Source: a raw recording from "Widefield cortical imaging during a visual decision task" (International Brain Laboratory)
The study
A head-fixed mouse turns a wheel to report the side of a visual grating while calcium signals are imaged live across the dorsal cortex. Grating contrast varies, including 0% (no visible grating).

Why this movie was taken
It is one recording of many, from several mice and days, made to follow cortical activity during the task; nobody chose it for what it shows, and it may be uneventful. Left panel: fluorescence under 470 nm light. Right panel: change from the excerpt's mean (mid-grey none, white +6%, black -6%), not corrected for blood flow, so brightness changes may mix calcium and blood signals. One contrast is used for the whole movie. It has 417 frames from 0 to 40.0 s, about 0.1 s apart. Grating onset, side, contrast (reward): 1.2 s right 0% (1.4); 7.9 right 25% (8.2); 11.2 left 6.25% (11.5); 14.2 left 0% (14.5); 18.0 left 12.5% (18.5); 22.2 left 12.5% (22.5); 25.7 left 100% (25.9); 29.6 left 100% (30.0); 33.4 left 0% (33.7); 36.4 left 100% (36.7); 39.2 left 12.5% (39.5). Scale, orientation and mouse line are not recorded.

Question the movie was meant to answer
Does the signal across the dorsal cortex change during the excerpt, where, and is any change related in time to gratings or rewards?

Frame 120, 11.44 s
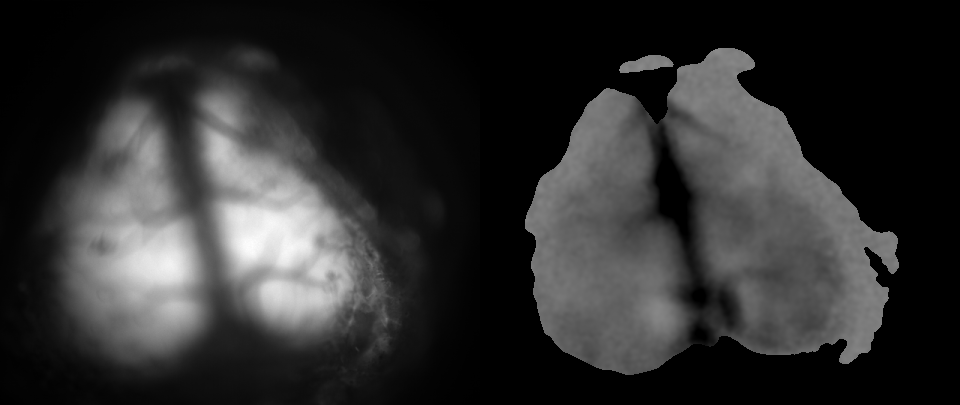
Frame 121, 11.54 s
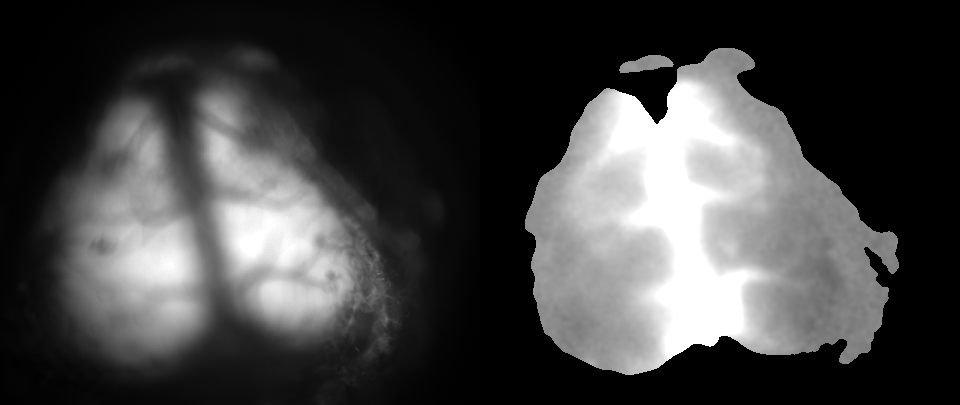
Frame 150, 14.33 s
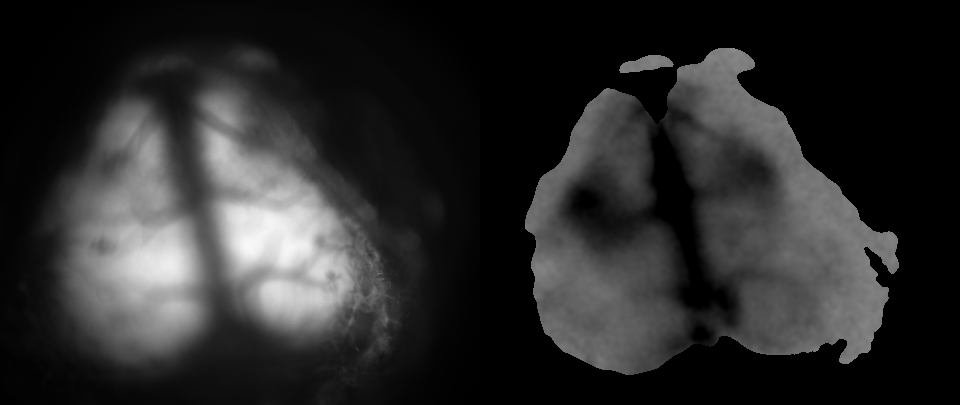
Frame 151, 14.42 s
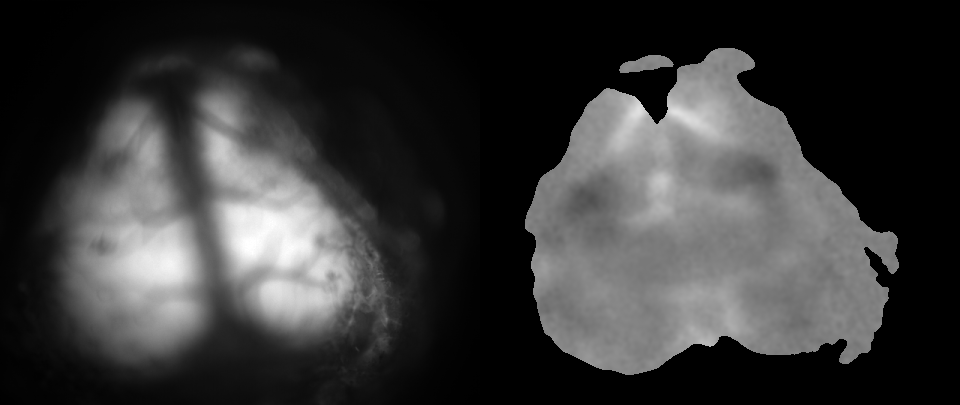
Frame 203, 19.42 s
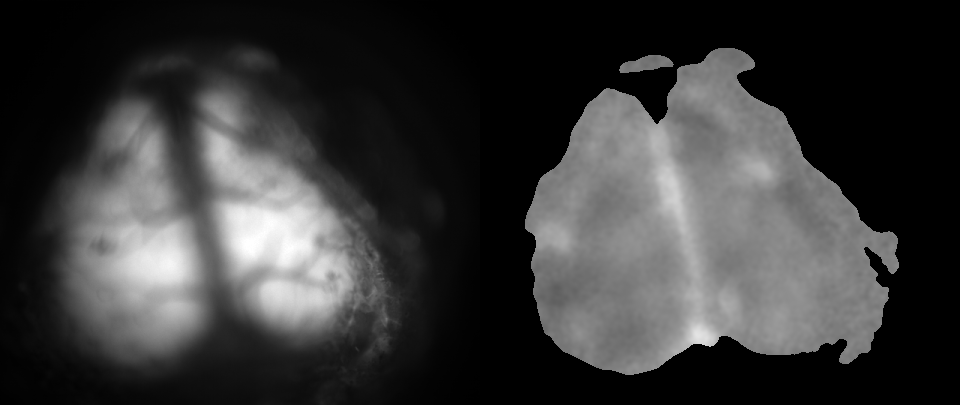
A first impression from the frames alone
Brief between-trial sinus events recur about 2.0-2.5 s after reward and 0.8-1.4 s before the next grating. The notes treat these flashes as having no trial near them, but their times line up with the trial cycle. Seen: the sinus rises at 10.38 s (only to its mean), 16.83, 20.77, 24.52 and 28.37 s. From the listed times, these fall about 2.2, 2.3, 2.3, 2.0 and 2.5 s after the preceding reward, and about 0.8, 1.2, 1.4, 1.2 and 1.2 s before the next grating. Established: this task requires a short still period (0.4-0.7 s) before a grating appears, so a movement delays the trial. Inference: the flash may mark the mouse's last movement, such as the end of licking or resetting posture, with the dark sinus and next grating following once it is still. The event would then help set grating time. The 5.67 s flash does not fit (4.3 s after reward), and the notes record no such flash in the 30.0-33.4 s or 33.7-36.4 s gaps, so the rule is partial.

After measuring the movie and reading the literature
Between-trial flashes are rare just before gratings
Between trials, the large vein along the middle of the mouse brain sometimes brightens for about a tenth to a third of a second; in six recordings only 3 of 46 such flashes fell in the last 0.6 s before the next picture, perhaps because they go with movements and the task waits for stillness, but no movement was recorded and no fixed delay after reward was found.

What could not be shown comes first. No wheel, lick, video or blood-corrected signal is available, so no flash can be shown to be a movement, and nothing shows that a flash delays the next grating. The one image test of delay that does not overlap the last moments before the grating was negative: early flashes (1.6-1.9 s after reward) occurred in 0 of 20 long and 0 of 14 short gaps of FD_21, and in 5 of 30 against 0 of 19 across all movies (p = 0.14). A wider window had looked positive (8 of 20 against 0 of 14, p = 0.011), but partly restates the scarcity described below.

The flashes themselves are real. In the main movie the midline vein brightens by 5-18% six times between trials, in raw as well as processed frames, with no repeated frames or lamp flicker. Two of six are mostly gone in one frame; the rest fall more slowly. Maps follow the vein and its tributaries and resemble the brightening after a rewarded wheel turn (correlation 0.69-0.95). In-plane slip cannot explain the size: a whole-pixel shift would change the trace by about 0.5%, and event shifts were at most 0.035 px, although trace and vertical shift do correlate. Axial motion and blood volume remain possible and inseparable.

The reported times are right for 5 of 6 flashes: 2.0-2.5 s after reward and 0.8-1.4 s before the grating. As a rule this fails. Uniform placement in those gaps is nearly as tight (p = 0.009-0.074, post hoc), and 0 of 3 other FD_21 movies shows the peak.

What survives is narrower. In six movies from three mice, 3 of 46 late flashes fall in the last 0.6 s before a grating, where 11.7 are expected (p < 0.001). It holds for cut-offs of 0.4-0.8 s and with any movie left out, and injected flashes are found there as well as elsewhere (286 of 295 against 258 of 295). No movie is significant alone, 22 of 46 events come from one, the 0.6 s cut was chosen afterwards, and in the main movie alone, at lower thresholds, two events do fall there.

The plain reading is selection: published Methods require 400-700 ms of wheel stillness before a grating, and movement restarts the timer. A movement-linked signal would then be rare just before gratings. That link is inference. The nearest opened paper, PMC12119086, already reports vessel-like non-calcium brightening with locomotion; only the pre-grating count is left as new. Interest is low. Aligning flashes to the wheel trace would settle it.

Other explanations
(a) Flashes tied to time since feedback (end of licking, stimulus removal about 1 s after reward) and fading before the grating, about 25%. For: main latencies span only 0.45 s. Against: no such peak in the other FD_21 movies; three FD_21 error-trial events come 2.6, 2.9 and 3.1 s after the error but 0.98, 1.06 and 0.88 s before the grating (n = 3); keeping latencies and reassigning gap lengths still gives 3 observed vs 15.0 expected.
(b) Chance, about 40% for the 2.0-2.5 s pattern in the main movie (p = 0.009-0.074, post hoc). Unlikely (<5%) for pooled pre-grating scarcity, though the 0.6 s cut was chosen after seeing the data.
(c) Calcium signal in midline cortex, about 10%. Against: vein-shaped maps and, in 2 of 6 events, a 7-10% fall in one frame. The other four fall more slowly and indicator kinetics are not recorded.
(d) In-plane image shift, <5%. The sinus trace does correlate with vertical shift (r = -0.84 main; -0.05 to -0.86 elsewhere), but a 1 px shift would change the ROI by only about 0.5%, and event shifts are <=0.035 px. The correlation may mean that movement accompanies flashes, or that brightness biases the shift estimate.
(e) Axial brain motion versus sinus blood volume: cannot be separated with 470 nm alone.
(f) Lamp, camera or display fault, <5%: the change is local, in both panels, with corner SD about 0.01-0.02 grey level and no repeated frames.
(g) Anticipatory stilling by the mouse, about 5%; not tested.

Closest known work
Nearest opened: PMC12119086 (passages). At locomotion onset apparent GFP fluorescence rises through hemodynamic occlusion, sometimes in vessel-like patterns; the sagittal sinus is suspected to contribute in ACC, and licking, chewing and locomotion are named as drivers of brain motion. Same: movement-linked, vessel-shaped, non-calcium brightening is known. Differs: two-photon GFP, no trial-interval timing. Left as new: only the count that midline flashes in uncorrected widefield movies are rare in the last 0.6 s before a grating (3 of 46).
PMC8137147 (opened, passages): same task and stillness rule; no imaging in it.
PMC8802326 (opened, passages): fidgets drive spontaneous neural and hemodynamic signals; no task timing or sinus flash.
PMC12408363 (opened, passages): IBL widefield and same rule; no flash in passages.
PMC9671502 (opened, passages): body movements decline before self-initiated lever pulls; different task.
PMC9512619 (not opened, abstract opening only): standardised spontaneous fidget in passively viewing mice, two-photon visual cortex.

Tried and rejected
Against my reading: (1) the short-gap contrast failed when the window was kept clear of the last 0.6 s (0/20 vs 0/14 FD_21; 5/30 vs 0/19 all, p = 0.14). (2) FD_21 without the main movie gave only 3/13 vs 0/11, p = 0.22, in the wide window. (3) No single movie shows significant pre-grating scarcity alone; main alone p = 0.08-0.66 across settings, and with thresholds 2.0-2.5% two main events do fall in the last 0.6 s. (4) At low thresholds the two other mice are not significant (8 of 43-46, p = 0.16-0.27 uniform). (5) Gap length did not differ with a flash (p = 0.51 main, 0.14 FD_21). (6) Four of six events do not vanish in one frame. (7) The sinus trace correlates with estimated vertical shift.
Also: a first shift script failed and was replaced by a self-tested one. No sinus-specific mouse paper was found in searches.
Excerpting: the right panel is a change from a 40 s mean and clips at 6%, so sizes were taken from the raw left panel. Neither averaging nor excerpting creates sharp local jumps present in raw frames, but 40 s excerpts with 8-11 gaps each, trial times rounded to 0.1 s and 0.1 s frames limit timing claims.

